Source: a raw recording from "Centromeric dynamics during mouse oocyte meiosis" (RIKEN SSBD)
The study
The collection holds confocal time-lapses of mouse oocytes in meiosis, made to follow SUMO, PIAS ligases, Sgo2 and PP2A at centromeres, and centromeric cohesion.

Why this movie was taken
It is one of several recordings of oocytes expressing a construct known only from its folder name, UBC9 (the SUMO-conjugating enzyme), and one of two in its session, probably consecutive parts. Green is probably tagged UBC9; magenta is not named for this set and is probably H2B-mCherry, marking chromosomes. No drug or other treatment is stated. Single panel, a maximum projection of 10 planes 2.7 µm apart, so depth is lost. 112 frames about 6.62 min apart, 0 to 734.4 min; 0.085 µm per pixel, field 30 µm, so only part of the oocyte is seen. The clock starts with the recording; the meiotic stage then is not recorded. Whole-field jumps are probably the microscope re-centring. Images are smoothed, gamma 0.8, with one fixed contrast per channel, so a weak channel can show mostly background; bleaching is uncorrected. The recording was not chosen for its content and may be uneventful.

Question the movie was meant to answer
Where is the green signal relative to the chromosomes, and do its level and distribution change over the recording?

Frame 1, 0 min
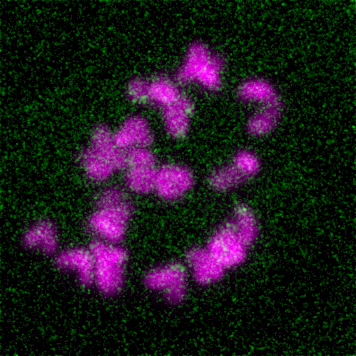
A mouse oocyte is filmed in meiosis, where 20 pairs of homologous chromosomes, each held by crossovers and cohesin as a bivalent, must attach to a spindle and separate while sister chromatids stay joined. Normally separase cuts arm cohesin at anaphase I, while Sgo2 and PP2A shield cohesin at the centromeres until meiosis II. UBC9, the only known SUMO E2 enzyme, passes SUMO to target proteins, often with PIAS ligases guiding it. The recording asks whether UBC9 gathers on chromosomes or centromeres, and whether this changes as meiosis advances.

The chromosomes, probably marked by H2B-mCherry, are already condensed into separate, thick, bent or lobed bodies that look like bivalents. They are scattered over roughly 20 µm, partly in a ring around a chromosome-poor centre, with no metaphase plate. This suggests early prometaphase I, soon after nuclear envelope breakdown, although neither envelope nor spindle is labelled and projection overlaps prevent a reliable count.

The probable UBC9 signal is weak and grainy, close to background, with a few faint patches at chromosome edges and ends. Mouse centromeres lie near chromosome ends, so these could be centromeric pools, but without a centromere marker that remains a guess.

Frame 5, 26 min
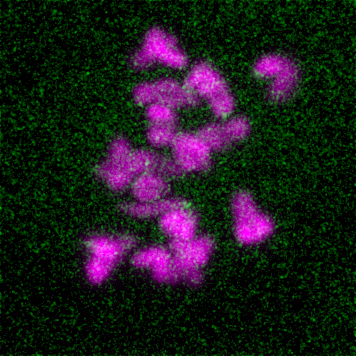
The bivalents are being moved individually but are not yet aligned, which fits early prometaphase I. Neighbours move a few micrometres in different directions between time points, so they are not simply drifting together. The outlying bivalent joins the nearest group by 13 min, and the chromosome-poor space in the lower half of the ring is largely filled by 26 min, narrowing the set from about 22 to 18 µm while its length barely changes. Motors and growing microtubules probably drive this; in mouse oocytes, microtubules nucleate from many organizing centres and become bipolar only gradually.

One slender bivalent spans about 5 µm at 13 min. It could be under tension from opposite ends, or merely turned side-on.

The probable UBC9 signal remains weak, with no clear overall rise. A faint patch does seem to stay at one end of that slender bivalent from 13 to 26 min, modestly favouring a real pool near a chromosome end over noise, possibly at a centromere.

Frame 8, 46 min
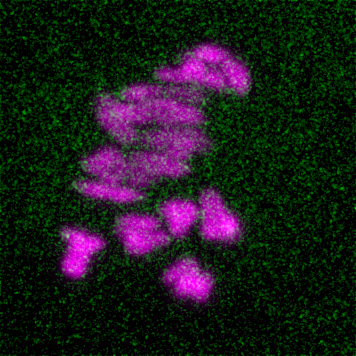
The oocyte is probably establishing a bipolar spindle, because the central bivalents now stretch along one shared direction instead of pointing every way. The order builds gradually: the upper bivalents already lie roughly parallel by 40 min and more do so at 46 min, so the axis seems to emerge as individual bivalents are turned and stretched. The shared direction runs across the long axis of the chromosome set, as expected if an unlabelled spindle axis lies that way and a rough plate is starting to form. A slender bivalent stays near 6 µm long in much the same orientation throughout, which favours tension over the side-on view considered earlier, though overlap could exaggerate other bars.

Congression is incomplete: the upper outlier joins its neighbours by 40 min, while the lower bivalents remain compact and separate. In mouse oocytes, early stretching can precede stable end-on kinetochore attachment.

UBC9 remains faint, but at 46 min small patches mark both ends of the slender bivalent and the outward ends of its neighbours. Centromeres pulled poleward would sit there, modestly strengthening the centromere reading.

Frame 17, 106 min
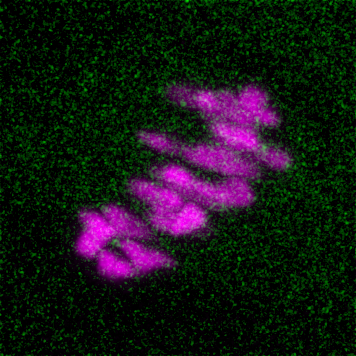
The bivalents are being gathered into one band on a spindle that is probably still maturing. The parallel order seen at 46 min was provisional: it loosens by 66 min, when central bivalents shorten or point in mixed directions, then returns over more of the set by 86–93 min. This fits early, unstable kinetochore attachments being lost and remade, although rotation of the set in depth could also hide the order.

The separate lower bivalents are drawn in meanwhile. The right-hand one turns from upright at 66 min to lie along the shared axis at 79 min, then merges with its neighbours by 86 min. By 106 min most bivalents are slanted bars, probably stretched between opposite poles, but they remain staggered rather than forming a tight plate, and the lower-left group is still partly compact. This remains prometaphase I, with no homologue separation.

UBC9 shows no sustained rise. Faint patches recur at some bar ends, notably at 79–86 min, but few stand out at 106 min, so centromeric enrichment remains uncertain.

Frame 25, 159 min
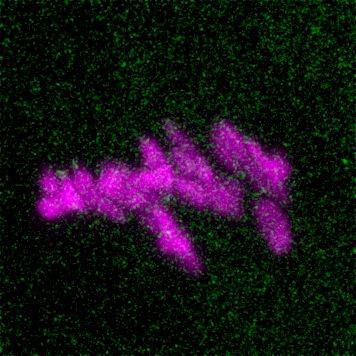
The spindle, or the whole oocyte, is probably turning while congression continues. The chromosome band swings by about 40°, most of it by 152 min, and the shared bivalent axis turns the same way by roughly 25–30°. Because the bivalents keep a crosswise order through this turn, they seem to be held in a common framework, supporting the inferred bipolar spindle; the lesser turn of the bars suggests that the band is also being sheared as bivalents shift along the spindle.

Within it, attachments are still being corrected. The lower-left bivalents, separated from the rest by a gap at 112–139 min, rejoin the band by 152–159 min. Others leave the band: one protrudes on the upper side at 126–139 min, and an elongated bivalent extends from the opposite side at 152–159 min. Such excursions in both directions suggest unequal poleward pulls or unstable kinetochore attachments, and with no sorting into two sets they are not anaphase. This remains prometaphase I.

UBC9 becomes fainter, by about a quarter around the chromosomes, and the loss is greatest toward one side of the field. Bleaching, or a change in the cytoplasm sampled, could explain it. Faint specks appear at some bivalent ends at 139 and 159 min, but their inconsistency leaves centromeric enrichment unproven.

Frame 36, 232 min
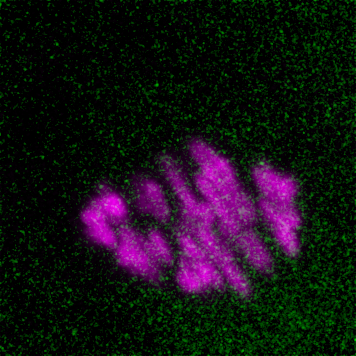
The bivalents keep congressing under opposing poleward pulls, and the band tightens, then opens again. The bivalent that jutted out at 159–172 min is drawn back by 185 min, still elongated and lying along the shared axis. By 205 min most of the set forms one staggered band of parallel bars, the most plate-like arrangement so far.

By 218–232 min the band is shorter but broader, with bars lying partly end to end and a chromosome-poor gap near its left side. Because the bars stay roughly parallel, this is probably a spindle tilt that shows a ring-like plate obliquely, although renewed staggering of bivalents along the spindle could look similar. No two sets move apart, so anaphase has not begun. The left-end chromatin stays compact and becomes hooked, so it may lack stable biorientation or may be turned toward the viewer.

UBC9 remains faint and grainy across the chromosomes, without consistent enrichment at their ends. Its background is somewhat higher on the lower-right side by 232 min, which suggests uneven cytoplasm within the projected depth more than recruitment to chromosomes.

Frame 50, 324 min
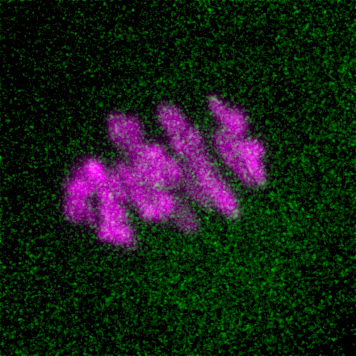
The oocyte is holding its bivalents under opposing poleward pulls and still has no tight plate. The bars keep a shared axis, which turns with the band by about 15–20° up to 278 min and partly back by 311 min, so spindle and chromosomes probably rotate together. Some bars span 11–12 µm, more likely two bivalents overlapping or lying end to end than one stretched pair. The outer right one shortens to about 9 µm by 311 min, probably as its parts shift or tilt. The left-hand gap largely closes by 291 min, but the chromatin there stays compact and hooked, so stable biorientation remains doubtful. No two sets separate: this is still late prometaphase I, with cohesion intact.

Probable UBC9 now rises modestly in the surrounding cytoplasm, most below and right of the chromosomes, which may be real accumulation or a shift in the depth sampled. Chromosomes show no matching enrichment, although faint specks mark several bar tips at 324 min, again compatible with centromeres.

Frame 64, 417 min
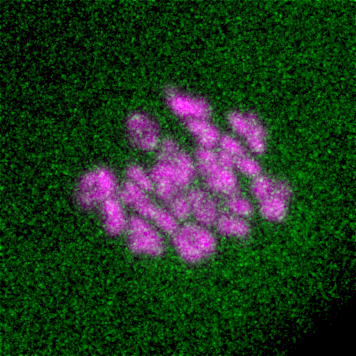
The oocyte still keeps its bivalents together, but the band opens repeatedly instead of tightening into a plate. It parts into clusters at 357 min, partly closes by 371–384 min, then spreads by 417 min into roughly 15–20 short bodies. That rough count fits 20 intact bivalents better than 40 separated homologues, and no two sets form, so anaphase has not begun. Many bodies still share a slanted axis, which turns by about 20° around 404 min; the spindle is probably rotating and tilting, showing the plate more obliquely. Failing alignment could look similar.

The long bars resolve into shorter bodies end to end, supporting overlap rather than extreme stretching. The left-hand hook likewise splits into neighbouring bodies, so its shape was poor evidence of faulty biorientation.

Probable UBC9 rises further in the cytoplasm, now on all sides, without clear centromeric enrichment. Its sharp loss beyond one corner probably marks the oocyte edge, about 9 µm from the nearest chromosomes; spindle migration toward the cortex is possible.

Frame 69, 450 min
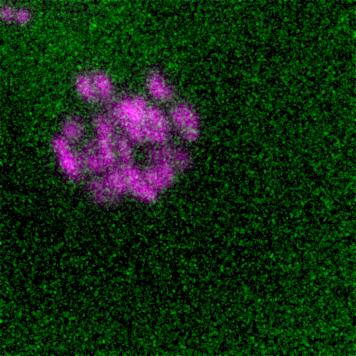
The oocyte goes through anaphase I. At 423 min bivalents are still stretched together; by 430 min the set breaks into many more, smaller bodies across about 18 µm, probably homologues just disjoining. By 437 min two groups lie over 10 µm apart, so most separation takes under about 14 minutes. They part along the axis the stretched bars shared, confirming the inferred spindle direction. Separase has probably cut arm cohesin after APC/C activation, while Sgo2–PP2A should keep sister centromeres joined; some bodies look two-lobed, as expected for such dyads.

The fully visible group tightens from about 14 to 12 µm into a ring by 450 min, and its trailing chromosomes draw closer. The other group is largely out of view, and which one enters the polar body is unclear. Anaphase so soon after 417 min means that spread was probably obliquely viewed metaphase I rather than failing alignment.

Probable UBC9 forms one broad bright zone at 437–443 min that covers both the visible chromosome group and the gap behind it, at up to about twice the level of the cytoplasm to either side. Its extent fits the whole spindle region better than a narrow midzone band, perhaps because organelles are excluded there, although no spindle marker tests this. It does not outline individual chromosomes, and the zone is weaker by 450 min.

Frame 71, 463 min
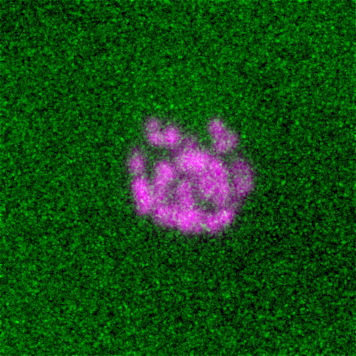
The oocyte is completing anaphase I: the visible homologue set packs together, shrinking from about 12.5 to 10.5 µm across. By 463 min the chromosomes on its poleward side form a continuous arc, while two-lobed bodies still project toward the former sister set. This cup shape fits dyads led by their centromeres with arms trailing, and the paired lobes fit sisters still joined, though no centromere is marked.

The field shifts by 463 min so that the other set, seen at 450 min, should be in view, yet it is missing. It has probably moved beyond roughly 20 µm as the spindle elongates, or left the imaged depth. The visible set has signal-filled cytoplasm on all sides, modestly suggesting that it stays in the oocyte; no polar body or furrow is seen.

Probable UBC9 is stronger and more even across the cytoplasm, by real accumulation or a depth change. The broad zone of early anaphase no longer stands out, as expected if it marked a spindle region now being remodelled, though brighter cytoplasm could also hide it. Chromosomes show only faint specks.

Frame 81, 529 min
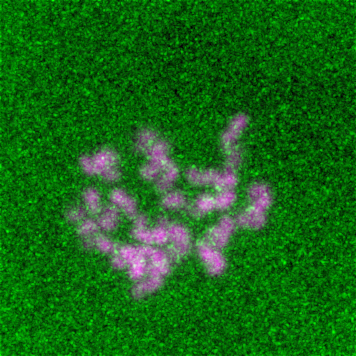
The oocyte probably moves from late anaphase/telophase I into prometaphase II. The retained-looking set stays packed at about 11 µm until 483 min, its cup becoming a lobed disc, then opens from about 490 min to about 17 µm by 529 min. Chromosomes remain condensed throughout, consistent with Cdk1 rising again without DNA replication; an assembling meiosis II spindle probably pushes them apart. Roughly 20 short or two-lobed bodies fit dyads with protected centromeric cohesion, but overlaps prevent ruling out some early sister separation. The roughly 5 µm arm that emerges by 516 min may be end-to-end dyads. There is no plate yet.

A bright UBC9-channel patch, up to about 5 µm, appears as a crescent beside the set at 496 min, rounds up by 509 min, meets the chromosomes in projection at 516 min, lies over them at 523 min and is gone as a distinct body by 529 min. It lacks its own chromosome signal, so it is not visible polar-body chromatin; a midbody remnant or a passing cytoplasmic body at another depth is possible, and its overlap with chromosomes need not mean contact.

Away from the patch, small UBC9 specks become distinct over several chromosomes from 509 to 529 min and are more frequent there than in nearby cytoplasm. This modestly favours some UBC9 on chromosomes on entry into meiosis II, but no centromere marker places them, and brighter surroundings or signal from the chromosome channel could contribute.

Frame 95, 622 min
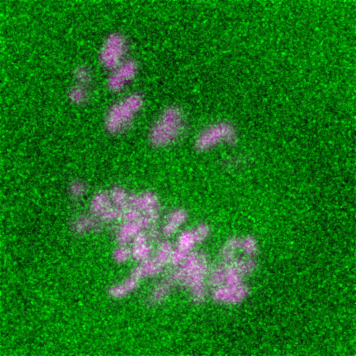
The two homologue sets separated at anaphase I probably come back together and begin to share one chromosome array. The set followed until now spreads to about 25 µm by 549 min, then abruptly gathers at 556 min, just as a second group of condensed bodies enters view. Both contain many short or two-lobed bodies, and together they carry about one and a half times the chromosome signal of one set, though part of the second may lie out of view and overlaps prevent a count.

By 576–582 min the first set has already formed a narrow band about 16 µm long with bars lying crosswise, as expected for dyads coming under bipolar tension on a meiosis II spindle, while the second is still scattered. The gap shrinks from about 9 to 4 µm by 576 min; the groups touch at 589 min, part slightly at 595 min and join again by 602 min, when the band lengthens to about 20 µm and gains chromosome signal. This suggests that some second-set dyads are captured. By 622 min the band is about 16 µm long, with several dyads still outside it.

A strip of cytoplasm about a quarter to a third dimmer in UBC9 separates the sets at 562–582 min and fades as they meet. It could be a regressing furrow, or simply the gap between two brighter spindle regions; it is far brighter than the space outside the oocyte. Failed or reversed polar body extrusion is likely, but an overlapping polar body remains possible, so retention of one set alone is now doubtful.

Probable UBC9 brightens in the cytoplasm by 622 min. Over the band it is only slightly higher than nearby, with occasional specks.

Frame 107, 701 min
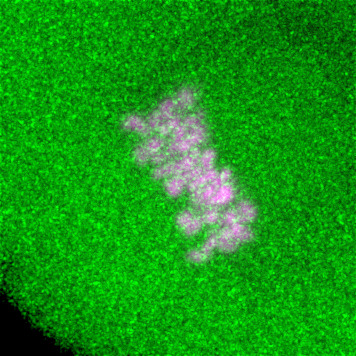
The chromosomes congress into one plate on what is probably a bipolar meiosis II spindle, but the fate of several outlying dyads is uncertain. At 622 min about five or six sharp bodies lie well outside the band; by 629 min all have gone, leaving only faint blurs where some may lie at another depth. The band does not gain a matching amount of chromosome signal. Bodies then reappear intermittently: one about 12 µm away at 635–642 min, two at 655 min, and two more distant ones at 668 min. So some dyads probably remain unaligned, or sit in separate chromatin, and move in and out of the imaged depth rather than all joining at once. One body near the band at 648 min appears to be captured by 662 min.

By 701 min the band is about 15 by 6 µm, denser but still ragged, resembling late prometaphase or early metaphase II. Earlier joining of the sets favours a common spindle, but the flickering outliers weaken the case that both sets are fully incorporated. The plate turns about 30°, mostly after 662 min, probably with the spindle. No sets part; mouse oocytes normally arrest at metaphase II through Emi2's inhibition of APC/C.

Probable UBC9 brightens in the cytoplasm, most toward the newly visible oocyte edge, which suggests accumulation or changed sampling depth. Specks over chromosomes fade into the brighter cytoplasm, without clear centromeric enrichment.

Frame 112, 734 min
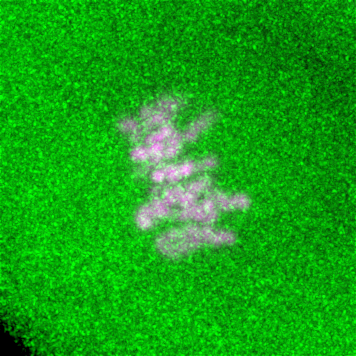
The dyads are probably coming under opposing pulls on the shared spindle, as expected near metaphase II. The ragged band resolves into crosswise bars by 721–728 min, many about 5 µm long, consistent with bioriented sisters stretched between poles, although overlapping dyads could lengthen some bars. The band turns about 10–15°, and by 734 min the bars fan out, more slanted at one end than the other, while gaps open along a plate now about 14 µm long. That may reflect a curved or tilted plate, or kinetochore attachments still adjusting; alignment is not yet stably tight. No two sets part, so there is no anaphase II.

A faint body recurs at the far margin at 708 min, about 14 µm away on the same side of the band as the earlier outlier. Congression therefore may be incomplete, or this chromatin may lie outside the spindle.

Probable UBC9 stays diffuse and cytoplasmic, with little further change. The recording ends with its overall rise clear, but its cause unresolved and centromeric enrichment unproven.

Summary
In meiosis I, a spindle pulls homologues apart while protected centromeric cohesion keeps sisters together. This oocyte starts with scattered bivalents, probably in early prometaphase I (0 min). They come to stretch along a shared axis between about 33 and 60 min and gather into a staggered band by 106 min, implying a bipolar spindle whose attachments are repeatedly corrected. The band turns, tightens and reopens, and at 417 min is still loose or seen obliquely. Anaphase I follows abruptly: bivalents disjoin by 430 min and two groups are over 10 µm apart by 437 min, probably after separase cuts arm cohesin. The visible set packs together by 463–483 min, then opens from about 490 min, staying condensed as expected on entry into meiosis II. Many two-lobed bodies at 529 min fit sister dyads. A second set appears at 556 min, meets the first at 589 min and partly merges with it by 602 min. Several dyads stay outside, vanish and reappear in the imaged depth. At 734 min the plate resembles late prometaphase or metaphase II, without sister separation.

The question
The movie answers this partly. Probable UBC9 is mainly diffuse. Its level is low at 0–80 min, falls by about 40% to a minimum near 165–205 min, then rises several-fold: moderate at 417 min, higher at 529 min and highest at 734 min. Bleaching would oppose the rise, so continuing translation of an injected mRNA is a plausible cause, though changing depth may contribute. In companion recordings from the session that begin before nuclear envelope breakdown, UBC9 fills the nucleus and is lost from it at breakdown, so the weak early signal probably follows its dispersal.

Through meiosis I and anaphase I the signal is modestly higher in a broad zone over and around the chromosomes, which fits the spindle region. Small specks over chromosomes also exceed matched noise in early prometaphase I and again at about 509–622 min, but they show no preference for chromosome edges overall and fade into the brighter cytoplasm by the end. Some could be centromeric; without a centromere marker this is unproven. Projection stacks different depths and could hide weak binding or exclusion.

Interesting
1. The homologue sets probably reunite at least partly after anaphase I (589–602 min), suggesting failed or reversed polar body extrusion. Oocyte-specific loss of Ubc9 blocks polar body extrusion [PMC9194678], so disturbed SUMO conjugation by the construct could contribute, as could light damage; yet a companion oocyte with the same construct shows a second chromosome set beyond its edge, as expected for a polar body. Confidence is moderate, because a polar body could overlap in projection and some dyads never visibly join. Whole-oocyte imaging with membrane and tubulin markers, uninjected controls and chromosome counts would test this.

2. A UBC9-channel patch up to 5 µm across lies beside the set at 496 min, over its chromosomes at 523 min and is gone by 529 min. It could be a midbody remnant or a SUMO-pathway body near the spindle, but a passing vesicle or autofluorescence is equally possible. Confidence is low. Midbody and SUMO markers, with an untagged fluorophore control, would distinguish these.

3. Anaphase I starts within about 15 minutes of a spread, loose-looking array (417–430 min). This could mean a tilted metaphase plate or a checkpoint that tolerates imperfect alignment. Confidence is low, and I favour tilt. Three-dimensional kinetochore tracking with a Mad2 or securin reporter would separate them.

